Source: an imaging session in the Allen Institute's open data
# VIP cells in visual cortex begin to answer missing pictures within twenty minutes, but barely do so while the mouse licks

In the first minutes of this session, VIP interneurons in a mouse's primary visual cortex treated a stream of pictures as if it were new. They answered each picture and all but ignored the occasional missing one. Twenty minutes later the same cells were climbing ahead of each picture and surging when it failed to come. These two modes were originally described on separate days, with novel and with familiar pictures. Here one population passes from the first toward the second in a single sitting.

The omission response also depended on what the mouse had just done. Every few seconds she braked and licked, the cells fell quiet, and a picture omitted at that moment went almost unanswered.

## The cells and the experiment

VIP cells, named for the vasoactive intestinal peptide they make, are inhibitory neurons concentrated in the upper cortical layers. Other work shows that they mainly inhibit somatostatin interneurons, which inhibit pyramidal cells, so VIP activity tends to release the local circuit from inhibition. Somatostatin cells inhibit VIP cells in return. VIP cells also receive cholinergic drive during running and are electrically coupled to one another (reviewed in Frontiers in Cellular Neuroscience, 2022, 16:811484).

This two-photon recording follows 49 VIP cells, 175 µm deep in layer 2/3, across a 350 by 400 µm field in a five-month-old female, head-fixed on a running disc. Activity is given as ΔF/F, the percentage by which a cell's calcium indicator brightens above rest. Many of the cells were faint, and some may be dendrites rather than cell bodies. Three bright cells supply over a third of the population average, so comparisons deserve more trust than absolute sizes.

A natural picture flashed for 0.25 s every 0.75 s, with grey between. The mouse earned water by licking within 0.75 s when it changed to another of eight pictures, and licking too early postponed the change. About 3% of flashes were omitted. This was her third session with these pictures, and she had met omissions in six earlier sessions. Five minutes of grey screen came before and after the hour-long task, and a repeated film came last.

She ran for 96% of the task, averaging 29 cm/s. She also guessed often, starting a bout of licks typically every 4.6 s. In the first 50 minutes she licked within a second of 94% of changes, against 26% of sham changes. Some answers came just too late, so only 75% of changes earned water. In the last ten minutes she largely gave up and answered 24%.

## 1. The omission response is almost absent at first and complete by about 20 minutes

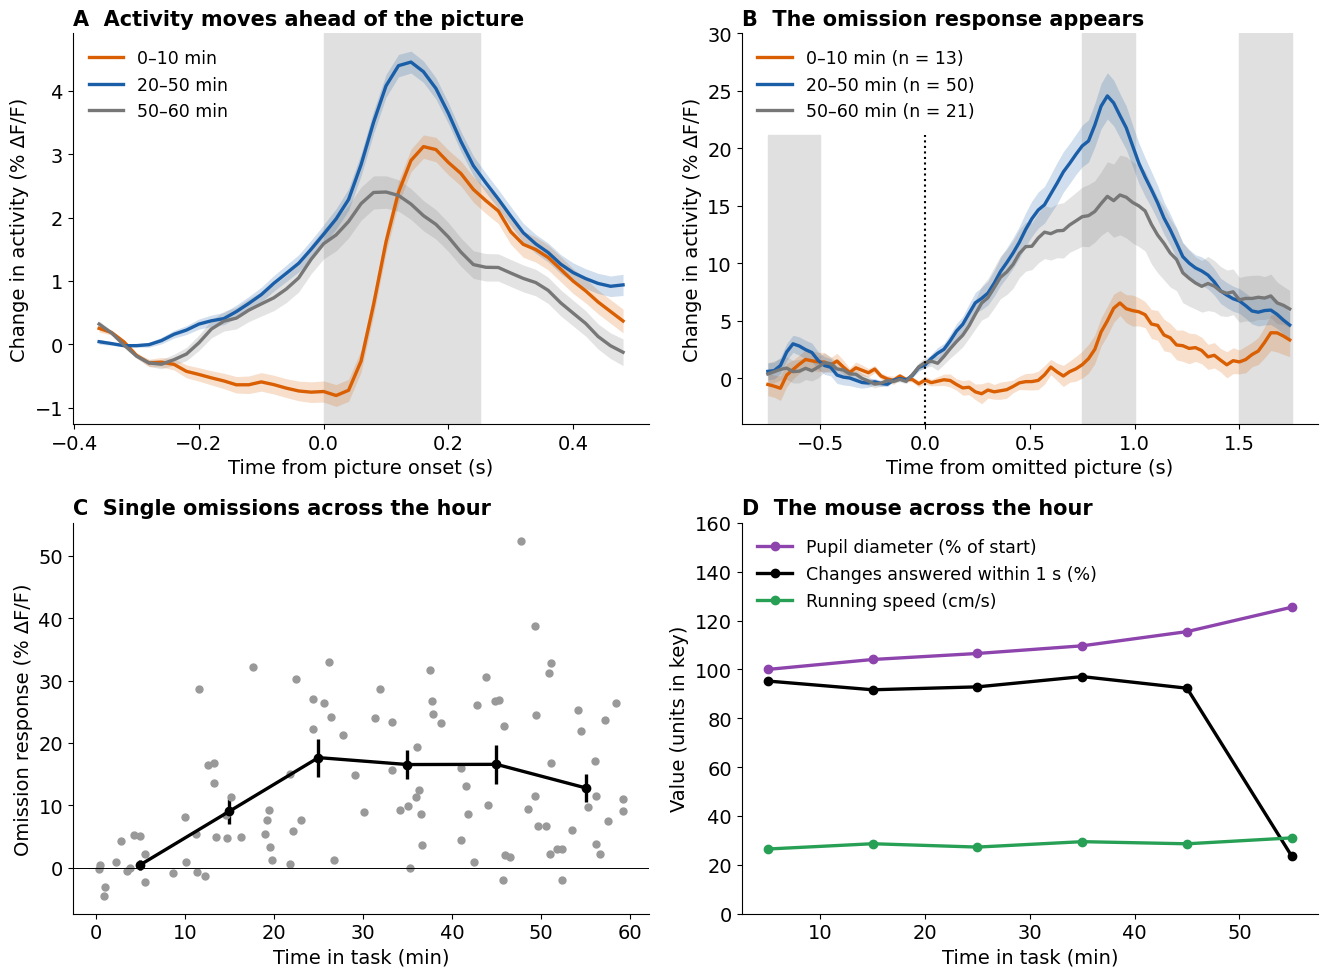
Averaged over the hour, the cells look conventional: 45 of 49 increased their activity during an omission. That average hides a large change (A to C; shaded bars mark pictures). Leaving aside omissions just after a lick, the 13 in the first ten minutes raised population activity by 0.5 ± 0.8% (mean ± standard error), no more than an ordinary flash cycle. Omissions in the next ten minutes raised it by 9%. The 50 between minutes 20 and 50 raised it by 16.9 ± 1.7%.

Ordinary flashes changed in the same direction. Early on, activity sank through the grey gap and jumped about 65 ms after the picture appeared. Later it began to climb roughly 200 ms before the picture. The number of cells with such a ramp grew from 7 to 23 to 33 across the three thirds of the task.

The response to the picture itself faded on a different schedule. In the most purely picture-driven cells it was about 6% through the first half hour. It fell to 3.6% by minutes 40 to 50 and to 1.5% once the mouse gave up. For much of the hour, then, the population carried both modes together.

Running does not explain the shift: speed during early and later omissions was 35 and 36 cm/s. Nor does a general gain or loss of signal, since one response grew as the other shrank. Resting brightness drifted by a median of 4%. In the brightest cells it rose by about 30%, but mostly in the second half hour, and cells that drifted more did not change more.

Garrett and colleagues (eLife, 2020) found that novel pictures drive VIP cells, whereas familiar pictures suppress them and bring out ramps and omission responses. One guess is that half-learned pictures regain some novelty overnight and lose it again with repetition. But a slow change in the animal's state fits too. Her pupil widened by 25% over the hour (D), and the cells were about twice as active on the blank screen after the task as before it, with no picture present. This session cannot separate familiarity from arousal or satiety.

## 2. Ramping cells are cells that prefer a blank screen

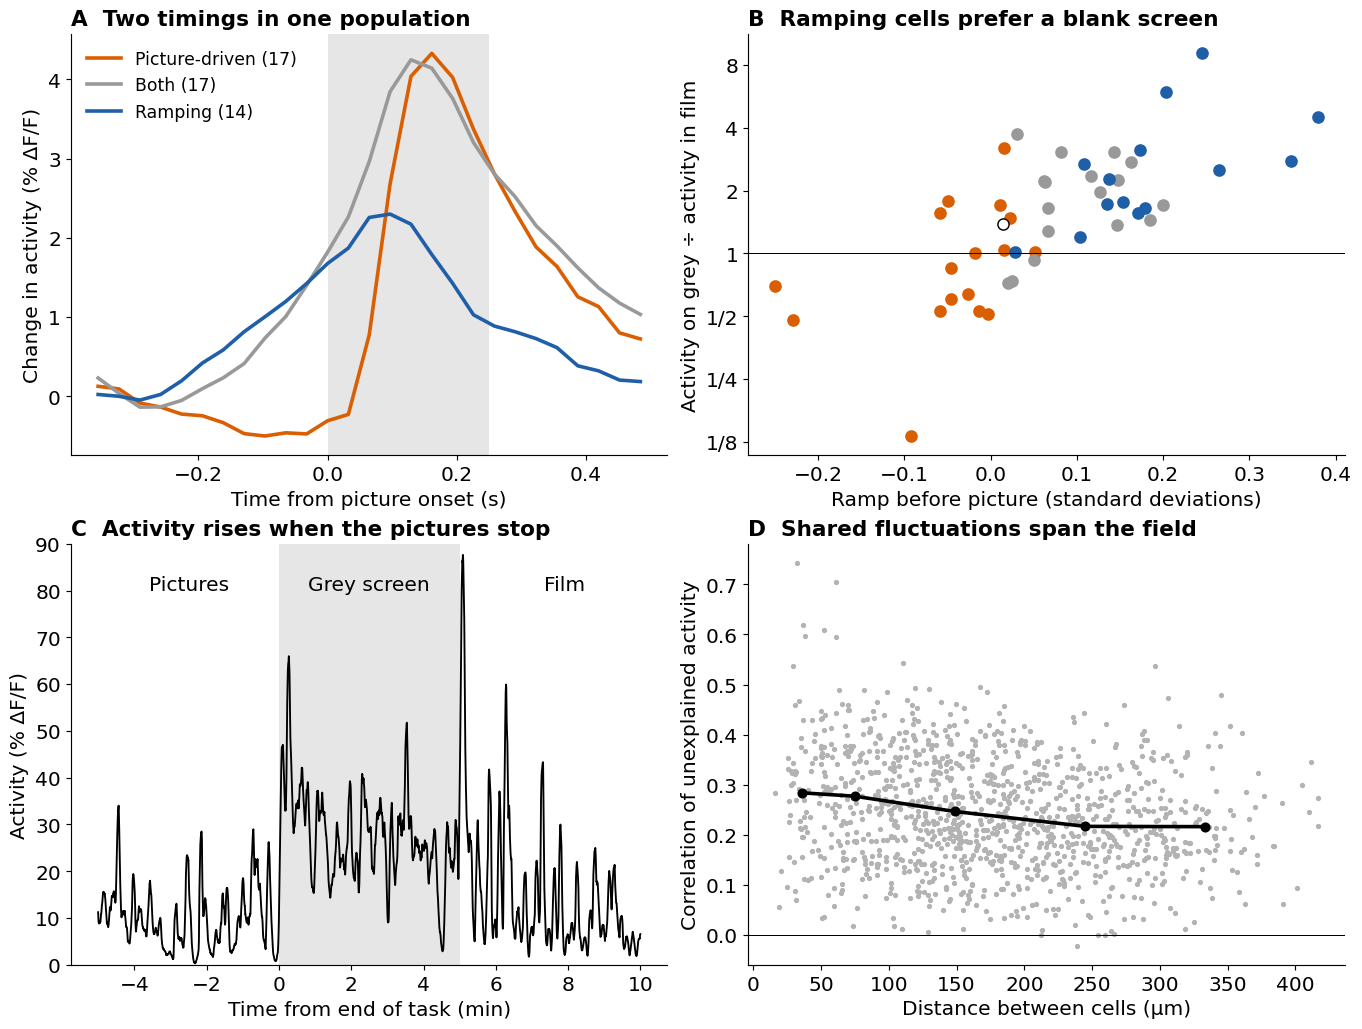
The cells did not all keep the same time (A). Over the whole task, 17 responded only after picture onset, 14 only ramped up beforehand, 17 did both and one did neither. These are divisions of a continuum, and the counts move when light from surrounding fibres is discounted more strictly (22, 9 and 12). A cell's position on the continuum was nevertheless dependable. Ramp strength agreed between interleaved halves of the data (correlation 0.93), and cells largely kept their rank from the first third to the last (0.68) while the whole population shifted.

Ramp strength predicted what a cell would do after the task (B). All 14 pure rampers were at least as active on the grey screen as during the film that followed, typically about twice as active. Picture-driven cells had a median ratio of 0.85. Across cells, ramp strength correlated with preference for grey at 0.70, and at 0.73 among the 15 cells with the cleanest signals. Stronger rampers also had larger omission responses (0.62).

When the pictures stopped for good, population activity tripled from 9% to 29% and stayed high for minutes (C). It rose in 45 cells, including most picture-driven ones. The step was the same at matched running speeds, and the pupil changed by only 2%.

Grey was not the strongest stimulus, however. The film's first ten seconds drove the population to about 70%, whereas the same scenes gave only 4% by the tenth showing. The preference for grey is therefore a preference over a film that had already been repeating.

Activity that persists for minutes on a blank screen is hard to read as an error signal for one missing picture. A simpler mechanism is that each picture inhibits the ramping cells, and they climb back toward their blank-screen level until the next one arrives. An omission lets the climb continue. Consistent with this, the omission response grew smoothly out of the ramp and turned down about 0.12 s after the next picture began. Nitzan and Buzsáki (Science Advances, 2025) likewise found that firing in visual cortex ramps without interruption through omissions. Somatostatin cells are a plausible source of the inhibition, since their contrast preferences are opposite to those of VIP cells (Millman and colleagues, eLife, 2020). They were not recorded here.

## 3. A stop to lick resets the population, even when water follows

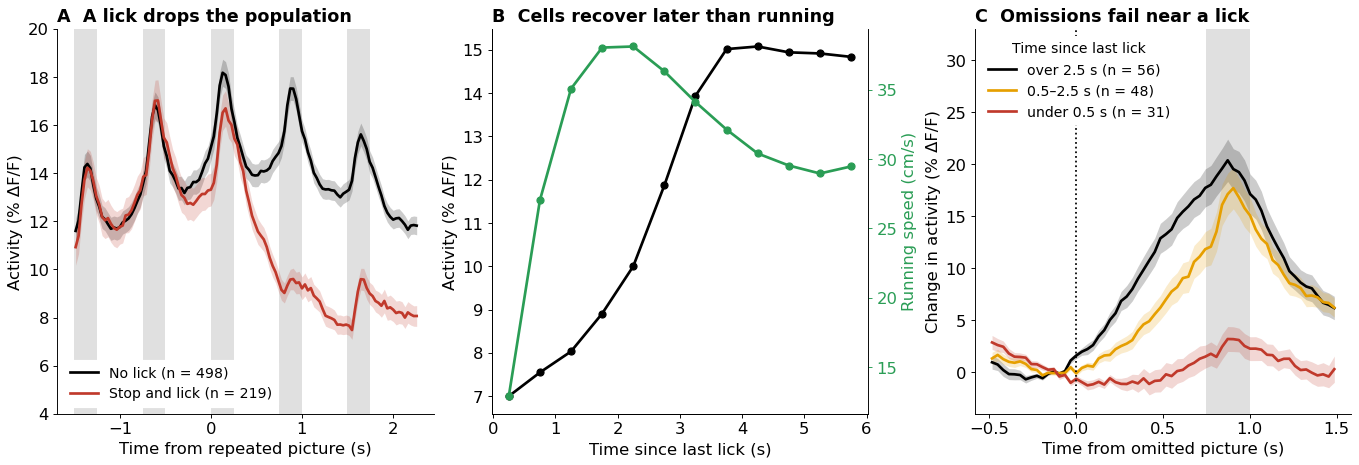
When the mouse licked at an unchanged picture, she slowed from about 30 to 14 cm/s, and population activity fell from 13.4% to 8.7% (A). After comparable flashes without a lick it held steady, at 13.9% before and 14.7% after. Activity was lower in 46 of 49 cells, or about two thirds with background light fully subtracted, and higher in none. The sharp calcium rises that stand in for firing dropped by 72%. Licks on the blank screen before the task also halved activity, so the reset needs neither a picture nor a reward.

Recovery was slow (B). The mouse regained full speed within two seconds of her last lick, but the cells needed three to four. Licking did shift the brain sideways by about 3 µm. That shift was largely over within a second, too soon to account for the lasting dip.

Water did not reverse the effect. In the seconds after a rewarded change, inferred firing fell by 88%. Activity again declined in 46 cells and rose in none. This contrasts with the cortex-wide activation of VIP cells by reward that Szadai and colleagues (eLife, 2022) found during early learning of an auditory task. A well-practised mouse may expect her water, and any small reward signal could be buried under the reset.

Licks nearly always came with braking, but braking alone did not reproduce the reset. On 76 occasions she slowed sharply without licking, from 39 to 21 cm/s on average, and activity rose slightly. Even the 15 deepest of these, near-stops mostly late in the task, lowered it by only a seventh, against a third with a lick. Loss of the drive that accompanies running may contribute, but the reset seems tied to the act of responding. It could reflect a pause in cholinergic input or a burst of inhibition.

## 4. The reset gates the omission response

The same missing picture had very different effects at different points in this cycle (C). More than 2.5 s after a lick, an omission raised activity by 15.3% (56 omissions). Between 0.5 and 2.5 s it raised activity by 9.2% (48). Within half a second of a lick the rise was 0.4% (31). Ordinary flashes at that moment gave a fall of 1.4%, so only about an eighth of the response survived. She had just been given water in 19 of those 31 cases, but the other 12 showed no response either.

This gate is separate from the slow change over the hour. After minute 20, omissions near a lick still gave only 1.4%, against 17.4% for those far from one. In the seven cases where the mouse had just licked but was moving faster than 20 cm/s, the response was also small, at 2%.

If the ramp is a release from inhibition, this is what one would expect. Removing inhibition reveals activity only when something is exciting the cell. My guess is that a steady input, interrupted when she licks, supplies that excitation and the missing picture merely uncovers it. Whatever the mechanism, a downstream neuron could not use these cells as a dependable detector of omissions.

## 5. The cells track the mouse's rhythm but do not forecast her guesses

VIP activity rises over the seconds before a lick, which makes it look like a growing decision. The rise is better explained as recovery from the previous lick. Flashes that drew a lick and flashes that did not were preceded by nearly the same climb (A in the figure above).

Elapsed time, running, pupil and picture together predicted false licks with a score of 0.786, where 0.5 is chance and 1 is perfect. Adding mean VIP activity moved the score to 0.789, and the slight remaining relation ran the wrong way, with more activity preceding fewer licks.

Picture changes did produce a brief burst, about twice that to a repeated picture (5.4% against 2.5%). While the mouse was working, the burst was 6.3% on the 137 changes she answered within a second and 3.8% on the nine she let pass. Nine are too few to settle whether it matters for detection.

Omissions affected her strongly. When she was working and had not licked recently, she licked at 76% of pictures that followed an omission, against 22% of ordinary repeats. Yet the preceding VIP response was no larger when she licked than when she held back (14% against 15%, p = 0.7). She already licked after 7 of 10 such omissions in the first ten minutes, when the population was not answering them. The average activity of these cells may set the conditions for visual processing, with the choice made elsewhere.

## 6. Each picture sets its own level of activity

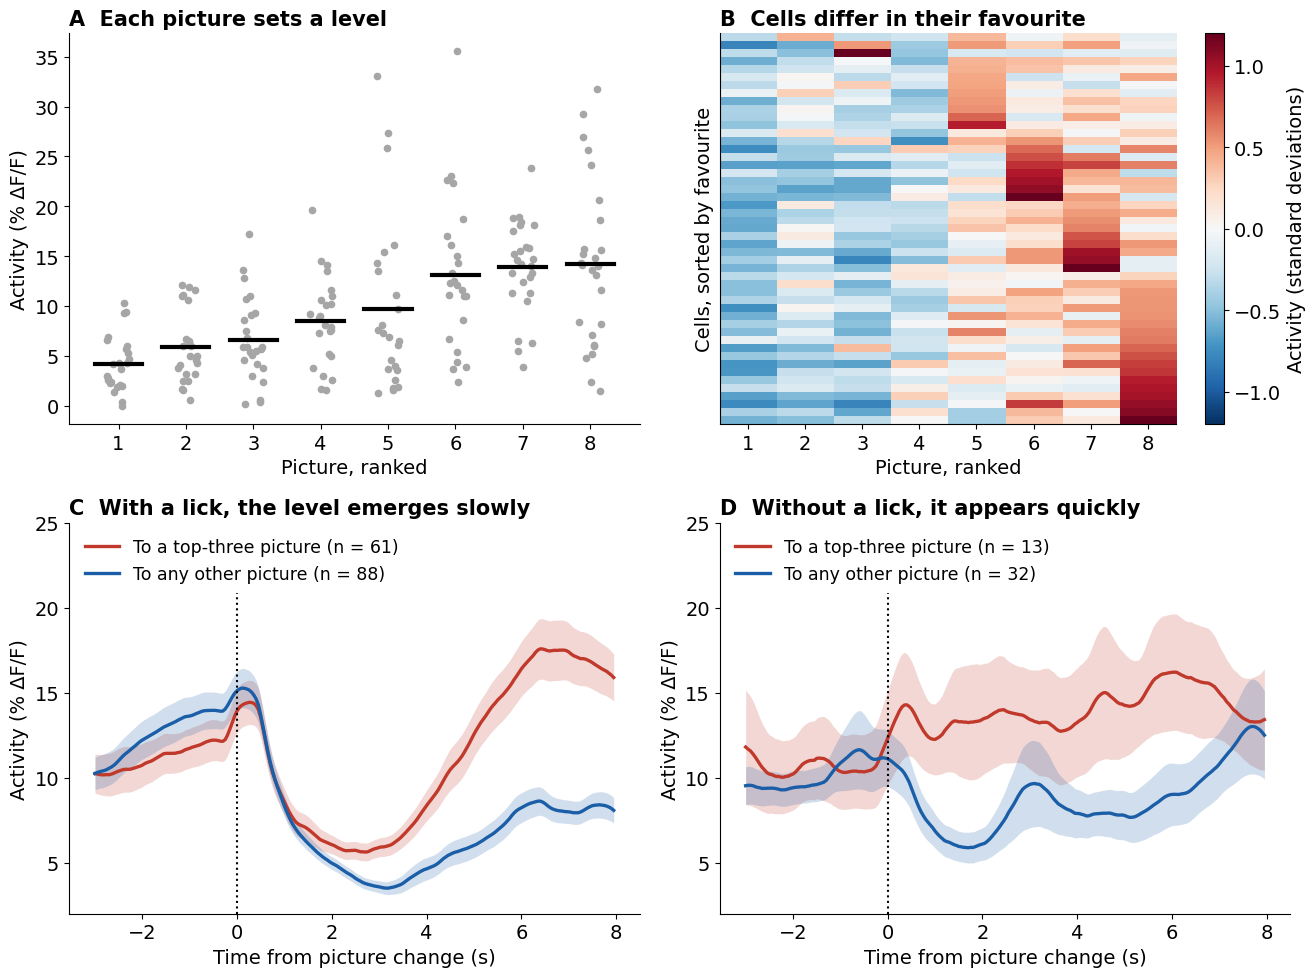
The pictures were matched in mean luminance, but the population did not treat them alike. Sustained activity ranged about threefold, from 4% under the least effective picture to 14% under the most effective (A; each dot is one run of repeats). Picture identity explained 28% of the variation among 197 runs, where chance gives 4%. It mattered for 44 of 49 cells after allowing for speed, pupil, gaze, licking and time.

The cells broadly agreed on which pictures were poor, and 46 had their favourite among the top four. Within those four they differed (B). As a result, one flash cycle of VIP activity identified the picture 64% of the time in held-out runs, against a chance level of 12.5%. The mouse's movements and eyes alone gave at most 22%. Patterns from the first half hour still identified pictures in the second at 53%, despite the change in timing.

When the mouse answered a change, activity dipped whichever picture had arrived, and the full difference took about six seconds to develop (C). That delay probably belongs to the lick reset. After the 45 changes that drew no lick, mostly in the last ten minutes, the three most effective pictures were already 7 percentage points above the rest within two seconds (D). The difference between pictures also extended into the grey gaps, where inferred firing differed ninefold, so it is more than the afterglow of the indicator.

The extra activity caused by an omission showed no detectable dependence on which picture was missing (p = 0.4), though each picture was omitted only about 10 to 20 times. That agrees with the unspecific omission responses described by Najafi and colleagues (iScience, 2025). The cells thus seem to carry a picture-specific background with a general response to blankness on top. Probably each picture strikes a different balance between local excitation and inhibition in this patch of cortex. Local contrast is a likely cause, but the pictures were not available to test it.

## 7. Momentary speed matters little, while a shared fluctuation spans the field

VIP cells are known as running cells, yet in this almost constantly running mouse, momentary speed said little about them. During the task, 29 cells correlated positively with speed and two negatively, with a median correlation of only 0.06. The population followed the speed of a second earlier somewhat better (0.22), as expected from its slow recovery after each lick. Its activity rose from 6% near standstill to about 12% at 25 to 35 cm/s, then fell to 9% above 45 cm/s. On the final grey screen, stronger rampers followed speed more closely (correlation across cells 0.62). This fits the idea that rampers receive a locomotor drive which pictures hold down.

Pictures, behaviour, brain motion and time together predicted only 24% of the moment-to-moment variance in population activity, and 12% for the typical cell. Part of the remainder was shared. Even with background light fully subtracted, the unexplained activity of 1,174 of 1,176 cell pairs was positively correlated, at 0.24 on average. Among the 15 cleanest cells the average was about 0.3. One common fluctuation accounted for 27% of this activity, against 3% by chance, and the next largest pattern for 6%.

Distance mattered modestly (D in the second figure). Correlations averaged 0.28 within 100 µm and 0.22 beyond 200 µm. Rampers and picture-driven cells were intermingled, and neighbours were not reliably more alike in picture preference. A few tightly linked pairs lay within about 60 µm, but these could be parts of one neuron. There was no clear division into separate assemblies. A widespread input such as acetylcholine could produce the common fluctuation, with electrical coupling or shared local excitation adding the preference for neighbours.

## What this suggests about the circuit

In this one field in one mouse, VIP activity depended on three things with different time courses. Pictures excited some cells and appeared to restrain others within a fraction of a second. A stop to lick lowered most of them, and they recovered over about four seconds. Over tens of minutes, the balance moved from activity during pictures toward activity between them.

If these cells disinhibit pyramidal neurons as they do elsewhere, that release would be weakest just after the mouse acts and fully restored about when she is ready to act again. Early in the session it would follow each picture, and later it would already be under way when the picture arrived. This consequence is an inference, since only the VIP cells were observed and nothing was manipulated.

